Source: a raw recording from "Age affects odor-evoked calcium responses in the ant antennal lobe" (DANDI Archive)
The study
The authors image calcium in the antennal lobe of living clonal raider ants (Ooceraea biroi) at about two weeks (nurse-like) or two months (forager-like) old, and test whether odour coding differs with age. Ants receive five general odorants, two alarm pheromones or paraffin oil solvent; odours are at 3% or 48%.

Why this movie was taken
It is one of many recordings in that comparison, not chosen for what it shows. A 60-day-old worker is given 48% 4-methyl-3-heptanone, an alarm pheromone, triggered from 2.4 to 7.4 s. GCaMP6s, in Orco-positive olfactory sensory neurons, reports calcium in their axons in the glomeruli. Right antennal lobe; up is lateral, right anterior, though the picture may be rotated or mirrored. Top: mean of 4 planes 25-70 µm deep; bottom: 85-130 µm. Left: fluorescence; right: dF/F against the first 3 volumes (dark grey none, brighter a rise, black a fall). Two-photon, 40 volumes 1.21 s apart, 0 to 47.18 s; pixels 0.385 µm. Only 8 of 33 planes are used, so some glomeruli are missed. Planes are aligned in x and y only; depth shifts can cause flicker or mottling, and bleaching slow dimming.

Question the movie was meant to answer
Does calcium in the glomeruli of this older ant change around the odour, and if so where, when and for how long?

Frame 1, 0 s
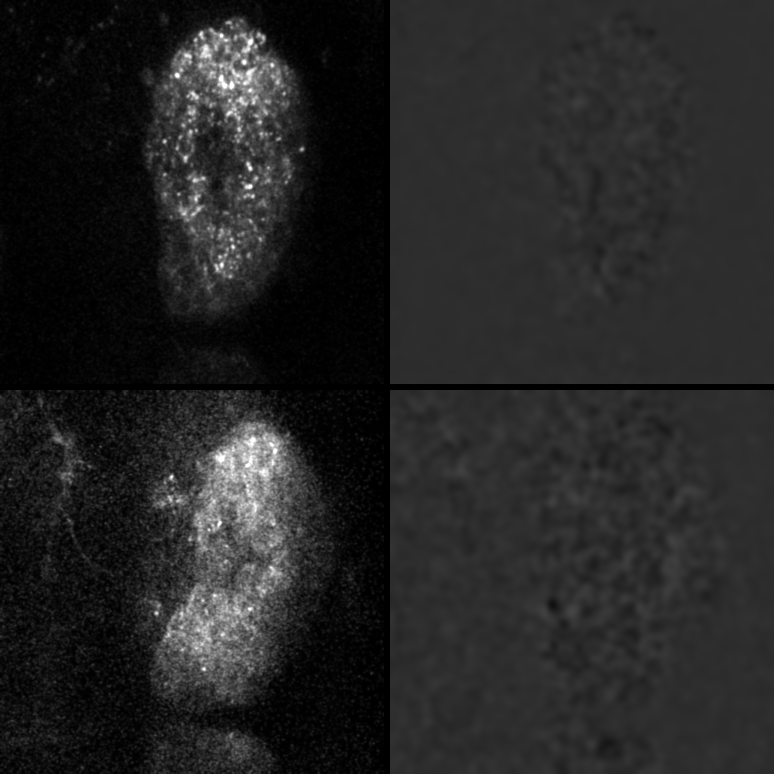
The right antennal lobe, the ant's first olfactory relay, is at rest before the pheromone arrives. Olfactory sensory neurons in the antenna send axons here. In insects generally, neurons sharing a receptor converge on the same glomerulus, where they excite projection neurons and local interneurons. Ants have hundreds of glomeruli, so an odour's identity can be carried by which few become active. When odorant opens receptor-Orco channels, spikes reach the terminals and calcium enters, driving transmitter release; GCaMP6s reports that calcium, so the signal is sensory input rather than lobe output.

Resting GCaMP6s already outlines the axon arbors: the shallow planes show a speckled shell of terminals around a dimmer core, probably where unlabelled neurites run, and the deeper planes show denser, smoother neuropil. A separate labelled neuropil just medial may be the opposite lobe.

No glomerulus stands out in dF/F at either depth, only fine mottling and one small dark spot in the deep planes, too small and isolated to read as glomerular inhibition. This volume is part of its own baseline, so near-zero change is expected. The test is whether 4-methyl-3-heptanone, which normally signals alarm, raises calcium in particular glomeruli of this forager-aged worker, and how long that lasts.

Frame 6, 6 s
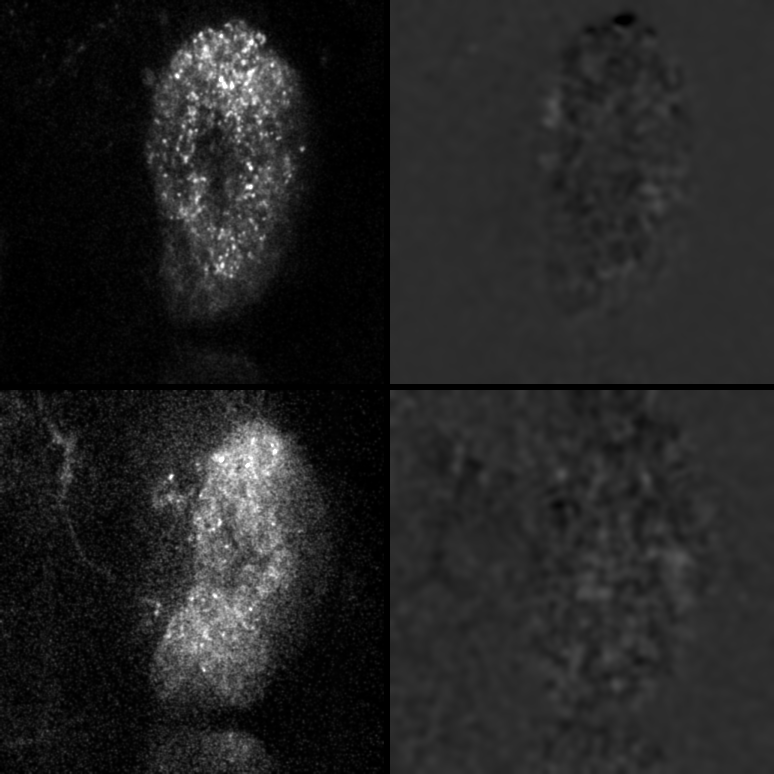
The axon terminals are probably just beginning to respond, about 3.6 s after 4-methyl-3-heptanone was triggered. Most of the lobe stays near or slightly below baseline, so the pheromone has not driven widespread sensory input in the sampled planes.

The best candidate is the anterior margin of the deep planes, where a faint patch strengthens between 5 and 6 s. In the shallow planes two small sites also brighten for the first time at 6 s, one at the posterior margin and a weaker one at the anterior side. If real, a few receptor-matched sets of axons are starting to fire together, with the delay reflecting odour travel to the antenna and GCaMP6s's rise time.

Tissue movement is still an alternative: the deep neuropil's texture shifted slightly at 4 s, and at 6 s the shallow lobe has a sharp dark spot at its lateral tip, while the thin process posterior to the deep lobe shows paired light and dark edges. Those losses should not be read as inhibition. A glomerular response should persist and grow in the same place.

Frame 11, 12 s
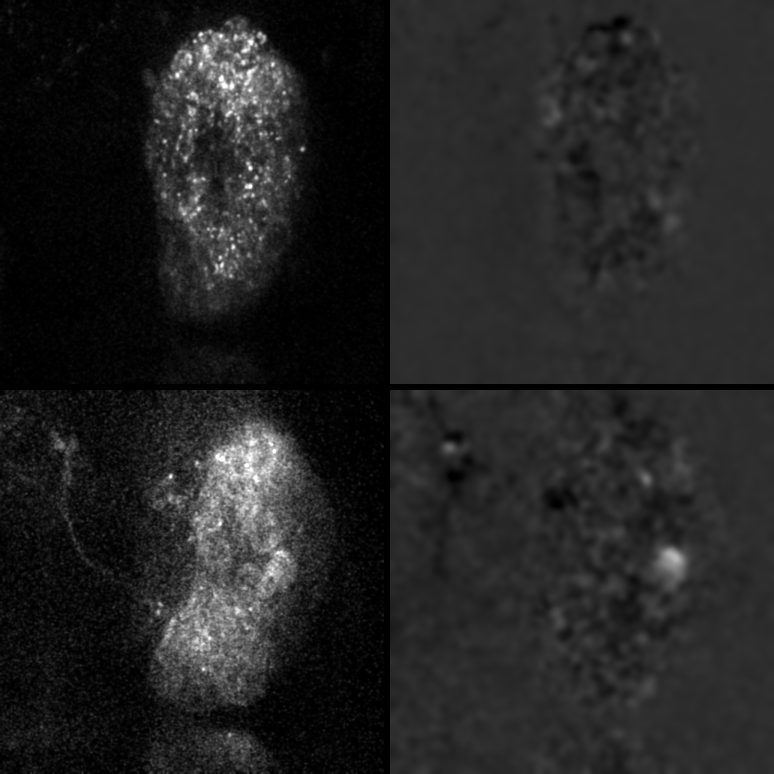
A single glomerulus at the anterior margin of the deep lobe is now strongly active: the faint candidate at 6 s grows in the same place through 7 and 8 s and reaches roughly 60% above baseline by 10 to 12 s, when its outline also stands out in the GCaMP6s fluorescence. The pheromone is probably exciting one receptor-matched set of axons most strongly, since most of the sampled neuropil stays near baseline.

Calcium is still high almost 5 s after the trigger ended. Slow GCaMP6s decay could delay a fall, but the rise after 8 s suggests that the axons kept firing, perhaps because odorant lingers at the antenna or these neurons adapt little.

Smaller inputs probably join it. A spot only about 4 µm wide, farther lateral in the deep lobe, rises just as fast at 7 and 8 s and is easing by 12 s; it may be a few axons, or the edge of a glomerulus lying mostly between the sampled planes. The posterior and anterior sites in the shallow planes also rise by 7 to 8 s and have weakened by 12 s. Their shared onset with the main response favours sensory input, but each is weak enough that a depth shift could contribute. Darkening at the deep posterior edge and paired light and dark on the thin process still fit tissue drift, not inhibition.

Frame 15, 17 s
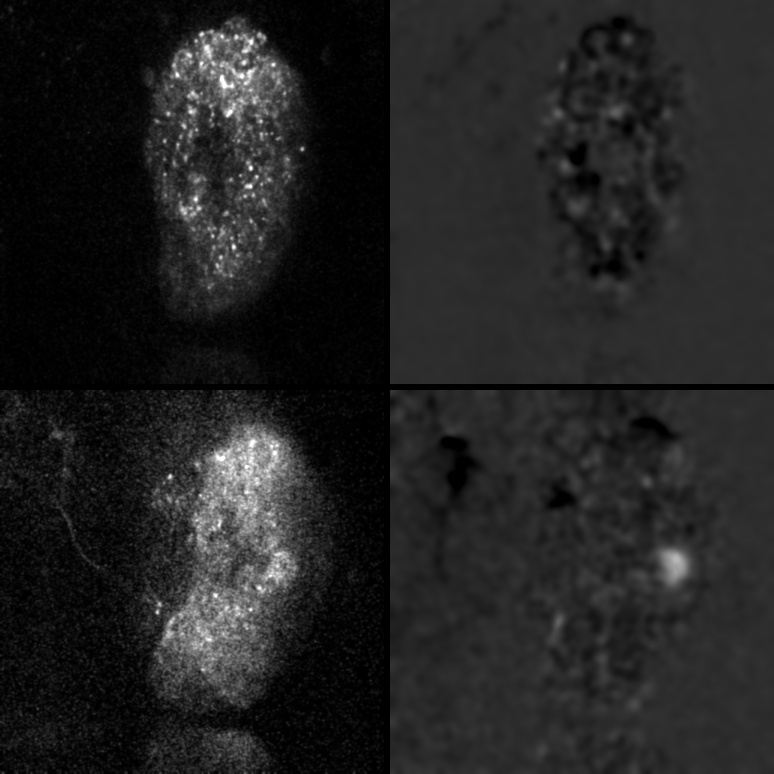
The anterior glomerulus in the deep lobe stays active from 12 to 17 s, with no clear decay almost 10 s after the trigger ended. That is longer than GCaMP6s's slow decay alone would normally explain, so its axons are probably still firing or clearing calcium slowly. Odorant lingering on the antenna, plausible at 48%, could keep the receptors occupied; the movie cannot separate this from intrinsically prolonged firing.

The smaller inputs behave differently. The tiny lateral spot falls to roughly half its earlier strength, and the shallow posterior and anterior sites sink into mottling. If these are sensory axons, they adapt sooner or were driven more weakly by the same odour. Neighbouring neuropil stays near baseline, so recruitment has not spread.

The tissue has probably shifted in depth: the thin posterior process becomes wholly dark, a dark crescent appears at the deep lobe's lateral tip by 16 s, and shallow mottling strengthens. These losses should not be read as inhibition, and the shift makes small changes in the active glomerulus's strength or outline unreliable, though not its persistence.

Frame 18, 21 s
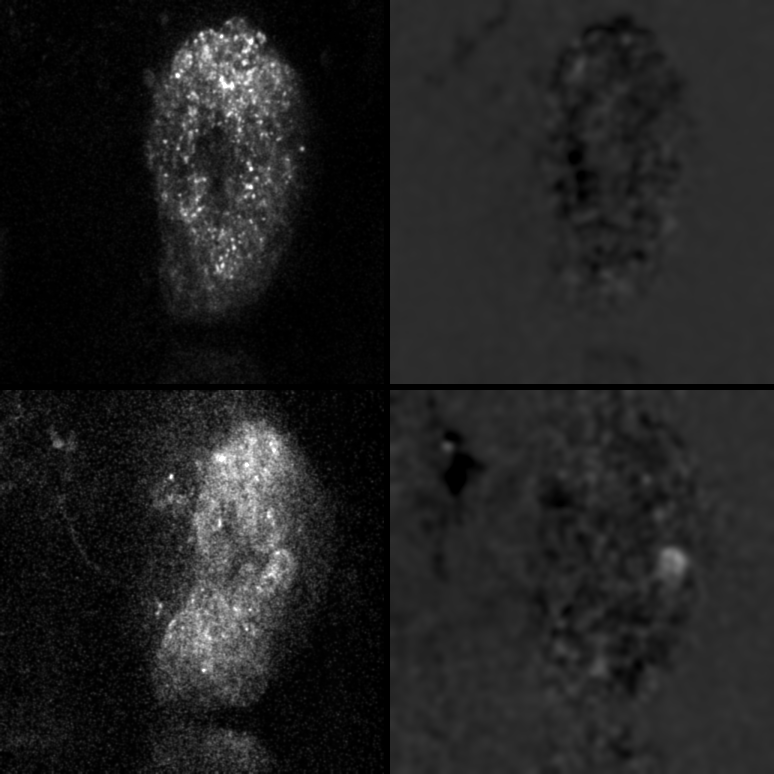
The anterior glomerulus is probably beginning to recover. Its dF/F slips only slightly to 19 s and then drops more sharply at 21 s, but stays clearly above baseline about 13 s after the trigger ended, in the same place. Fewer spikes are probably reaching these terminals as odorant leaves the antenna or the receptors adapt, letting pumps and exchangers clear calcium faster than it enters. An abrupt stop in firing would leave only GCaMP6s's decay of a few seconds.

Depth drift probably exaggerates the last step: the whole deep lobe dims slightly at 21 s, and the glomerulus looks more ring-like. The rate of recovery therefore cannot be read from that one volume.

No second glomerulus joins in. The tiny lateral spot has almost gone, and a patch in the posterior-lateral deep neuropil flares at 18 and 19 s but comes and goes between volumes, so it does not count as a stable response. Slight darkening elsewhere fits bleaching or drift better than inhibition.

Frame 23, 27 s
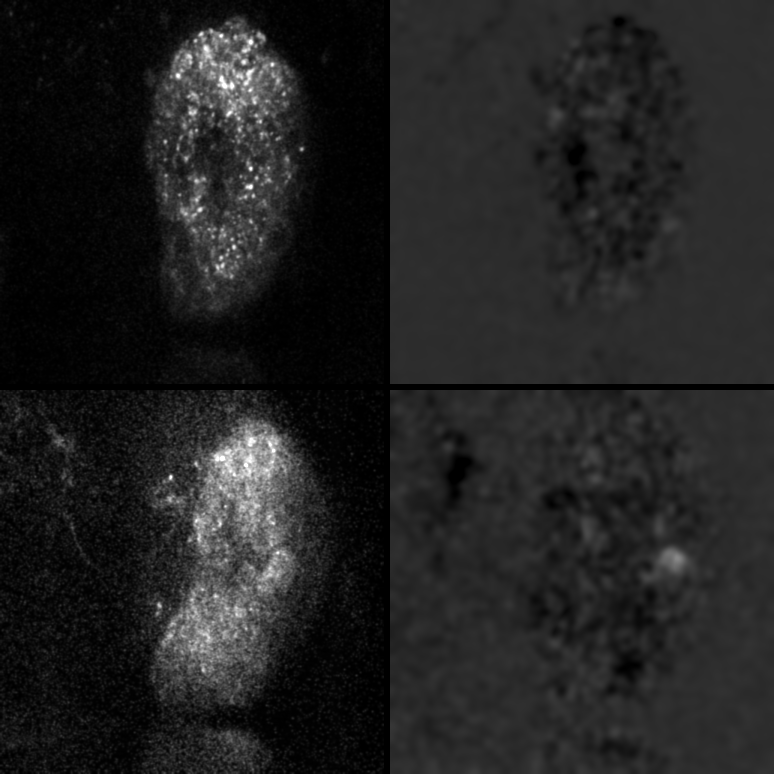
The anterior glomerulus is still active almost 20 s after the trigger ended, and it is recovering gradually. Its dF/F stands a little higher at 22 s than at 21 s, so the sharp drop at 21 s was mostly a passing dip, perhaps optical; from 22 s it declines steadily, from about 50% above baseline to about 40% at 27 s.

So slow a fall means calcium clearance only slightly exceeds entry in these terminals. A weaker but sustained firing is likely, probably kept up by residual pheromone at the antenna or by slow receptor shut-off. Slight dimming of the whole deep lobe, from bleaching or depth drift, adds little to the decline.

The sustained response remains private to this one glomerulus. Faint patches near it and in the central deep neuropil at 27 s are too brief to count, while the dark posterior process and the persistent shallow mottling still fit tissue displacement rather than inhibition.

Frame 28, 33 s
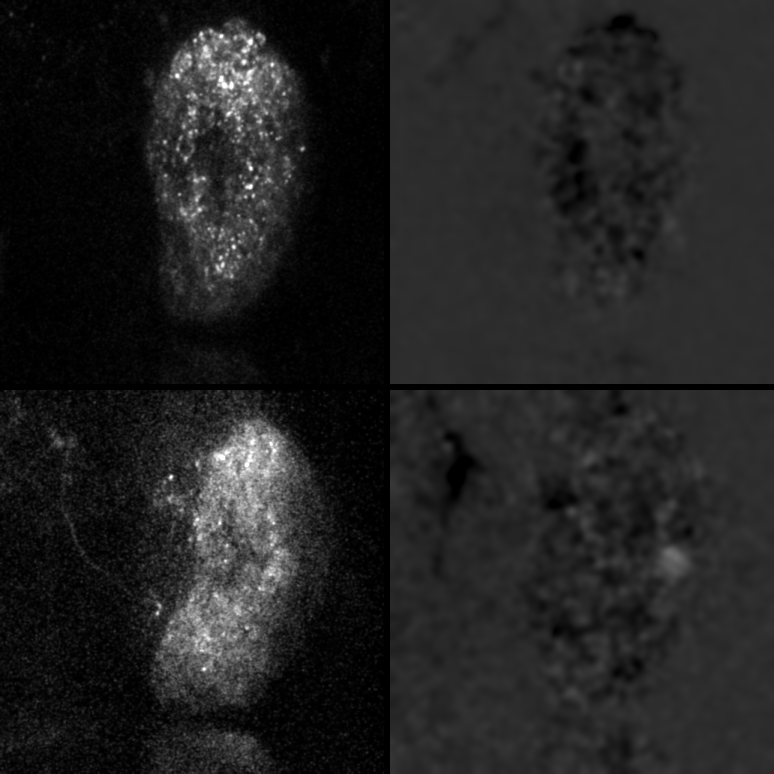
The anterior glomerulus has recovered about half way: its calcium is still above baseline about 25 s after the trigger ended, but by 33 s its dF/F is about half its peak, near 30%. It eases down from 28 to 33 s with small reversals no larger than flicker, and its outline fades into the surrounding GCaMP6s fluorescence.

Calcium clearance still only slightly exceeds entry in these terminals, as residual pheromone leaves the antenna or the receptors slowly shut off. A time course this long is set by the drive or by calcium handling, since GCaMP6s itself would have relaxed within seconds. Depth drift could contribute, because the deep posterior edge, the thin process and the shallow lateral tip stay dark.

No other glomerulus is recruited. Faint patches in the central deep neuropil change from volume to volume, so the lasting sensory input is confined to one glomerulus among those sampled.

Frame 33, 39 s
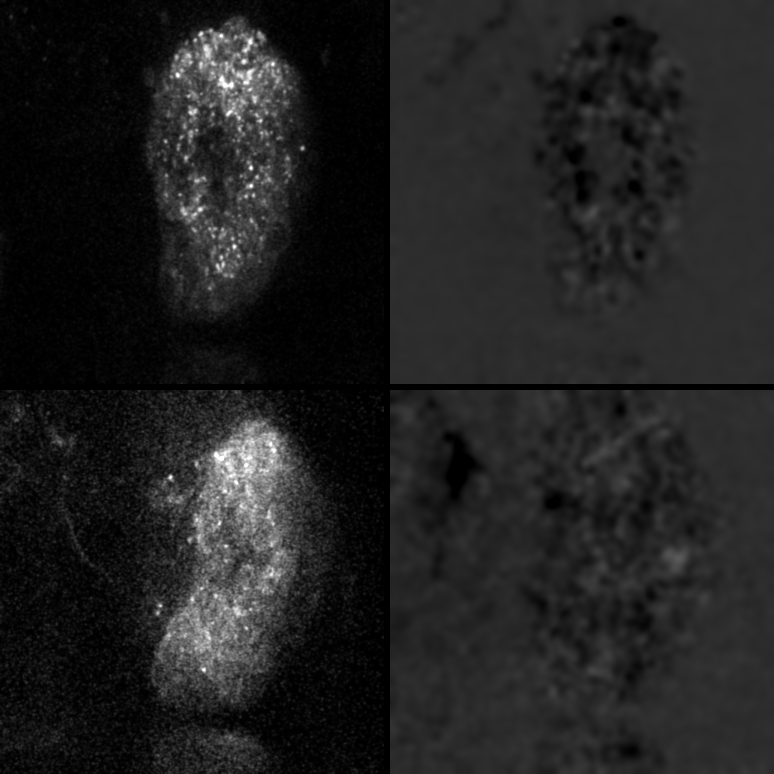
The anterior glomerulus keeps recovering but has not returned to rest almost 32 s after the trigger ended. Its dF/F slips from 34 to 36 s and is about a third of its peak at 38 and 39 s, a small patch in the same place that is still brighter than anything else in the deep lobe. Calcium extrusion probably outpaces a dwindling entry as the last receptors close.

A brief tissue displacement at 38 s makes any single value here uncertain: the deep lobe shows a bright lateral rim, a ring lateral to the active glomerulus and stronger dark mottling, and at 39 s a thin oblique streak. None of these persists in one place, so no second glomerulus is recruited, and the shallow planes show only darker mottling, not inhibition.

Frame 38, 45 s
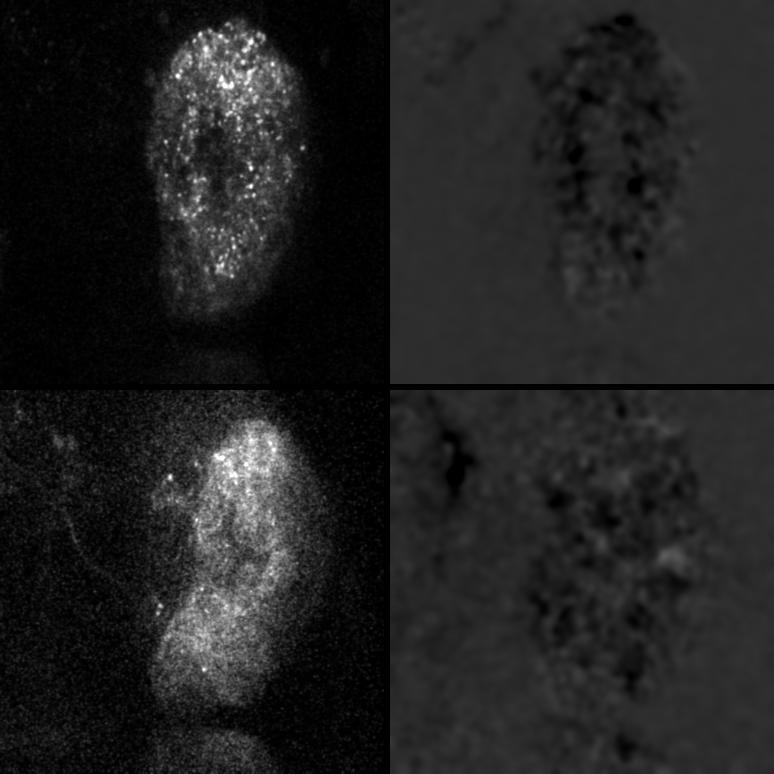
The anterior glomerulus is nearing recovery but still carries a weak calcium signal in the same place about 37 s after the trigger ended. Its dF/F is slightly stronger at 41 s than at 39 s, then drops to about 15% by 44 and 45 s. The bump is no larger than the flicker between volumes, so the slow decline is probably continuing.

A few axons may still be firing on residual pheromone, with extrusion slightly ahead of entry. Tissue displacement is a serious alternative for so small a signal, since a dark edge borders the patch medially at 44 and 45 s, so the remainder could be partly optical.

A fainter patch, more lateral and posterior in the deep neuropil, recurs from 40 s, clearest at 41 and 42 s. It arises too late and too weakly to call recruitment. The darker shallow mottling and dark posterior process still fit displacement, with some bleaching, rather than inhibition.

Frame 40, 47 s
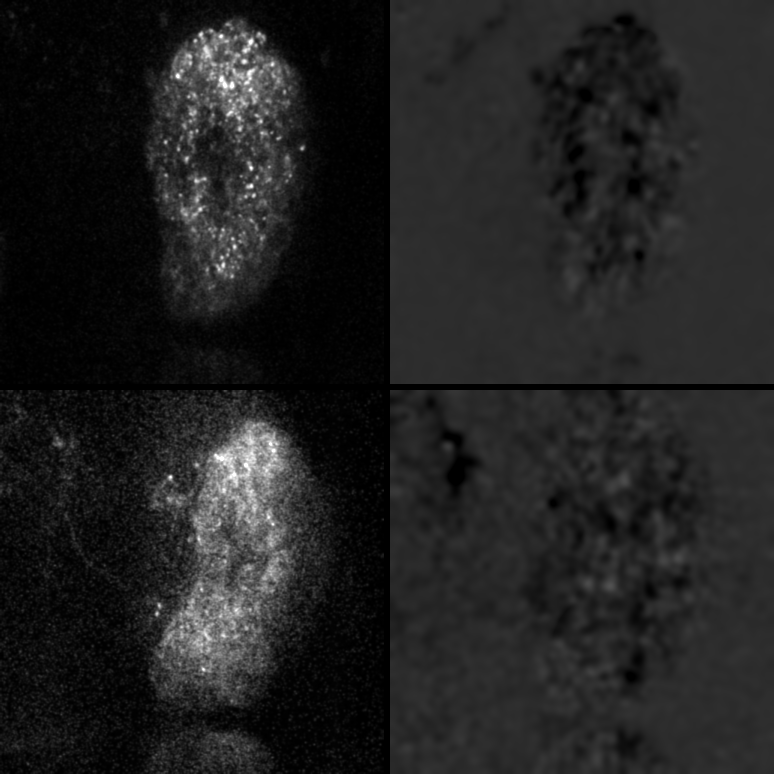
The anterior glomerulus is now barely distinguishable from rest, almost 40 s after the trigger ended. Its dF/F patch is distinct at 45 s, fainter and streaked at 46 s, and at 47 s only a weak remnant in the same place, no stronger than spots in the central deep neuropil and within the scatter of the resting volumes. Extrusion has probably almost caught up with entry, but the deep mottling also rearranges between these volumes, so tissue displacement could hide a small remainder, and two volumes cannot prove full recovery.

Over the whole recording, 4-methyl-3-heptanone gave this older worker one strong, lasting input: a single deep anterior glomerulus, emerging around 5 to 6 s, strong from 10 to 17 s, then recovering slowly over about 30 s and reaching half its peak near 33 s. A tiny deep lateral spot and two shallow sites rose at the same onset but faded within about 5 to 15 s, so they are probably weaker inputs rather than proven glomeruli. Unsampled glomeruli could also have responded. A single trial cannot show whether age affects this coding.

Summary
Olfactory sensory neurons carry odour information from the antenna to the antennal lobe. In insects generally, axons sharing a receptor converge on one glomerulus, and calcium entering their terminals drives transmitter release onto projection neurons and local interneurons. GCaMP6s reports that terminal calcium, so this movie shows sensory input rather than lobe output.

At 0 s no glomerulus stands out. After 4-methyl-3-heptanone is triggered at 2.4 s, one glomerulus about 10 µm wide at the anterior margin of the deep lobe begins to brighten around 5 to 6 s. It is strong from 10 to 17 s, at about 60 to 70% above baseline and well after the trigger ends at 7.4 s, so its axons probably keep firing. Calcium then declines slowly and fairly steadily, apart from a one-volume dip at 21 s: about half the peak at 33 s, a third at 39 s, and barely distinguishable at 46 to 47 s. A tiny deep lateral spot and two shallow sites, posterior and anterior, rise at the same onset but are smaller and fade within about 5 to 15 s. The rest of the sampled lobe shows no stable response; scattered darkening fits tissue displacement and bleaching better than inhibition.

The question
Yes: calcium rises in one deep anterior glomerulus after the odour trigger, and probably briefly and weakly at a few smaller sites. The movie answers this partly. The location and existence of the main response are clear: the glomerulus is unremarkable at 0 s, bright at 12 s, still active at 27 s, weak at 39 s and nearly lost at 47 s. Onset is less certain, because the first faint rise at 5 to 6 s overlaps with small tissue movement. The end is also uncertain, because displacement could hide or mimic a small remainder, and the smaller sites are not proven glomeruli. Unsampled glomeruli may have responded. With one trial, no solvent control and no young ant here, the movie cannot show odour specificity or an effect of age.

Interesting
1. Calcium remains raised for more than 30 s after the trigger. Lingering odorant, slow receptor shut-off or slow calcium clearance could prolong the alarm signal. A second 4-methyl-3-heptanone recording from this ant also shows a rise at the matching place lasting beyond 25 s, so the persistence is probably repeatable; its cause is unknown. Measuring odour at the antenna with a photoionisation detector while recording from sensilla would separate these.

2. Only one sampled glomerulus responds strongly and lastingly, even at 48%. A narrowly tuned receptor could give alarm a nearly dedicated input channel. In a separate recording from this ant the related alarm compound 4-methyl-3-heptanol, which clonal raider ants also carry in the head (PMC9941220), drives what appears to be the same site plus others farther medial, so this input may serve both compounds. I am confident about the main response in these planes, less so about the weak sites, and not about the whole lobe. Imaging all 33 planes over a concentration series, with repeats and solvent, would test it.

3. While active, the glomerulus has a brighter, uneven outline around a dimmer centre in fluorescence, although dF/F, which is smoothed, is more filled. Sensory terminals may concentrate in its rim. My confidence is low, because averaging planes and depth drift can alter outlines. High-resolution confocal imaging of labelled sensory axons and projection neurons would test it.

